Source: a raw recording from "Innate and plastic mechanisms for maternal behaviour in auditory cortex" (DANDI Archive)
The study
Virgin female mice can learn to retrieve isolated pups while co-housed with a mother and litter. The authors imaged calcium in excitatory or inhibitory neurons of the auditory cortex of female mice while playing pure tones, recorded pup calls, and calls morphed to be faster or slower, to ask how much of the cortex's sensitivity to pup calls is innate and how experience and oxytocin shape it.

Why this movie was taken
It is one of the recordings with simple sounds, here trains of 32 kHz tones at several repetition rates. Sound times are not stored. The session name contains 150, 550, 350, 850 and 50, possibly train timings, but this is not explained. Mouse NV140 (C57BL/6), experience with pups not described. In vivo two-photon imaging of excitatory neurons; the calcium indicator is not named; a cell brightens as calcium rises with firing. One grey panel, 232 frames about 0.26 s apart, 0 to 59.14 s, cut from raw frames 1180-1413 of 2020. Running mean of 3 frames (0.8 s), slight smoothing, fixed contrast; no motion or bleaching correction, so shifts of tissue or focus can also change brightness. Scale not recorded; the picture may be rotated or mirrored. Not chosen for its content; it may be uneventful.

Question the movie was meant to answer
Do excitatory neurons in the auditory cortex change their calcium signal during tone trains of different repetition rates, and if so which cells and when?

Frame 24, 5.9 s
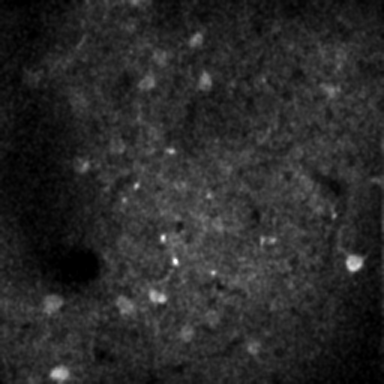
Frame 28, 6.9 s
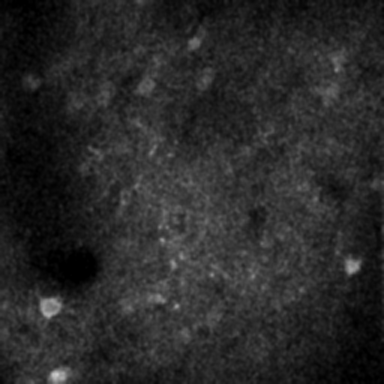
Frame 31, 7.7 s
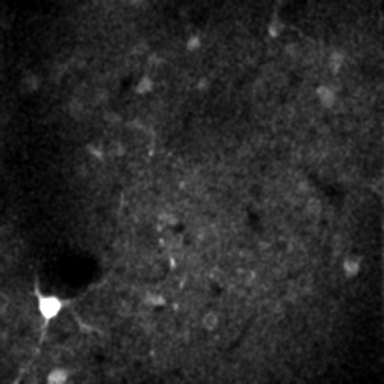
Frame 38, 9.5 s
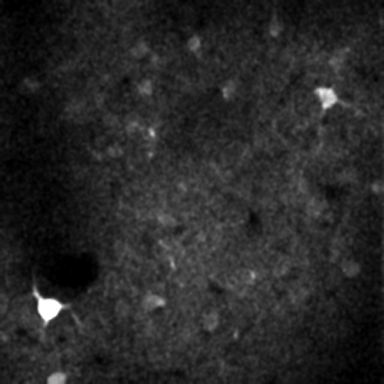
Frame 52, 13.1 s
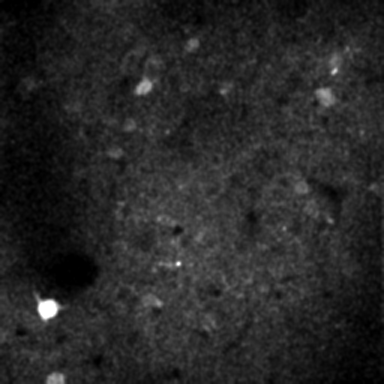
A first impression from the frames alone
A repeating set: two distant puncta flare in the same episodes as the bending neurite. Seen: the notes describe 'distant' and 'far-side' puncta one by one, but they fall at the same sites. The nearer one is bright at 18.4 s, 32.8-33.8 s and 55.6 s, near the neurite's events at 17-20, 31.5 and 54-56 s. It tends to come level with or after the neurite's peak. The farther one is visible at 5.9 s (after allowing for the tissue shift), through about 13-17.4 s, at 32.8 s and at 55.6 s. Inference: scattered sites recurring together could be boutons or dendrite segments of one largely out-of-plane cell, or separate cells in one small ensemble. The lag of up to about a second at 32 s argues against a single spike filling one neurite. The nearer punctum is also faintly active near 38 s, so the link is not exclusive.

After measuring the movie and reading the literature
A distant spot often flares with one neurite
In one mouse's hearing cortex, a bright speck flared with a thin nerve branch some distance away in 6 of the speck's 9 events over two short recordings, but each also flared alone, and a second speck joined in only one of the recordings.

First, what could not be tested: no sound times and no z-stack exist here, so neither the cause nor the cell identity of these flares can be shown, and only about a minute of each raw recording is available.

The reader proposed that two distant puncta belong to a repeating set with a bending neurite. After registration the sites are fixed. The nearer punctum flares with the neurite in 4 of its 6 events, near 18, 33, 38 and 55 s. The neurite's events at 6 and 41 s have no detected partner, and the punctum flares alone at 0.8 and 12.5 s. Correlation is 0.53, with shift p 0.034; the event count gives p 0.034 or 0.091 depending on threshold. Because the pair was picked by eye in this movie, that alone is weak.

A second recording from the same mouse covers the same field and was not used to choose the pair. There the punctum shares 2 of 3 events with the neurite and correlates at 0.53 (p 0.029), above all 240 other distant spots, though the next is close at 0.507. I therefore keep this claim: in this one field, 6 of 9 punctum events coincide with the neurite. The farther punctum shares 0 of 3 events there, and its main-movie link is 4 of 7 (p 0.106); it should leave the set.

The lag is not general. The punctum is later in 3 of 4 main-movie episodes and in none of two elsewhere, and brightness clipping and the running mean blur onsets.

Processing is unlikely to have made the pairing: it holds on still frames, without the population mean, with non-overlapping averages, and when any single episode is removed. Excerpting does limit the number of events, and focus shifts before 8 s could have hidden or revealed some solitary ones.

I infer two separately driven processes recruited together, at about 60%. Main-movie beads on the neurite agree at 0.96, far above 0.53. Against me, in the second movie they agree at only 0.70, and events are nearly simultaneous, so one out-of-plane cell remains possible at about 25%. Private bouton transients on a shared axon are known (PMC12488484), as are sparse, variable co-tuned ensembles in auditory cortex (PMC12685297). What is new is only this pair. The source paper could not be opened. The observation is ordinary, and half of it repeats.

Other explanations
1. One mostly out-of-plane cell. For: pairing repeats in both movies; second-movie events nearly simultaneous, and within-neurite r there only 0.70. Against: solitary events (3 of 9 for P, 2 of 8 for the neurite), main r 0.53 against 0.96. Bouton-private events (PMC12488484) would reconcile this. About 25%.
2. Chance overlap of sparse bursts. For: only six shared events; main event p 0.034-0.091; the main pair was chosen by eye; next-best spot nearly equal; second-movie p rests on two events. Against: leading partner in the second movie. About 12%. For F, chance or loose sharing is the preferred reading.
3. Motion, focus, neuropil or display. Against: unchanged on still frames, local background subtracted, link with displacement N 0.16, P -0.12. About 3% for the whole link.

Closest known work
Nearest: PMC12488484 (opened by passages): boutons on one corticostriatal axon share most transients but have private ones. Same pattern of partial sharing; there the axon is known and the region is striatum.
PMC12121936 (opened by passages): disconnected axon or dendrite ROIs far apart can be one neuron; grouped by zero-phase correlation. Same problem; CA1 axons with ground truth.
PMC12685297 (opened by passages): sparse, intermingled, variable co-tuned ensembles in auditory cortex; somata with known sounds.
Not opened, abstracts in search only: PMC8376248 (stable and transient cortical ensembles); PMC6974354 (widespread correlated tuft transients in single L5 cells).
What is left as new: only this particular pair in this field, not a new kind of event.

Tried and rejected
Population beat: weak ~10 s component in pooled onsets (13% of power), but removing the population mean leaves N-P at 0.52.
Shared parent soma: the soma at (119,307) correlates 0.32 with N, 0.02 with P; a soma at (188,277) correlates 0.41 with P and -0.02 with N, so the two have different somatic partners in view, neither proven.
A fixed set: pair structure is barely stable over movies (Spearman 0.08; 18% of strong pairs stay above 0.4 against a base of 5%). (289,300) and (258,304) keep a neurite link in the second movie (0.40, 0.37), (223,233) does not (-0.01).
Averaging: using every third frame, so running means do not overlap, N-P is 0.52-0.55 and 0.51-0.55.
A joint p of 0.0017 for P is not used as evidence, since it includes the movie in which the pair was chosen.

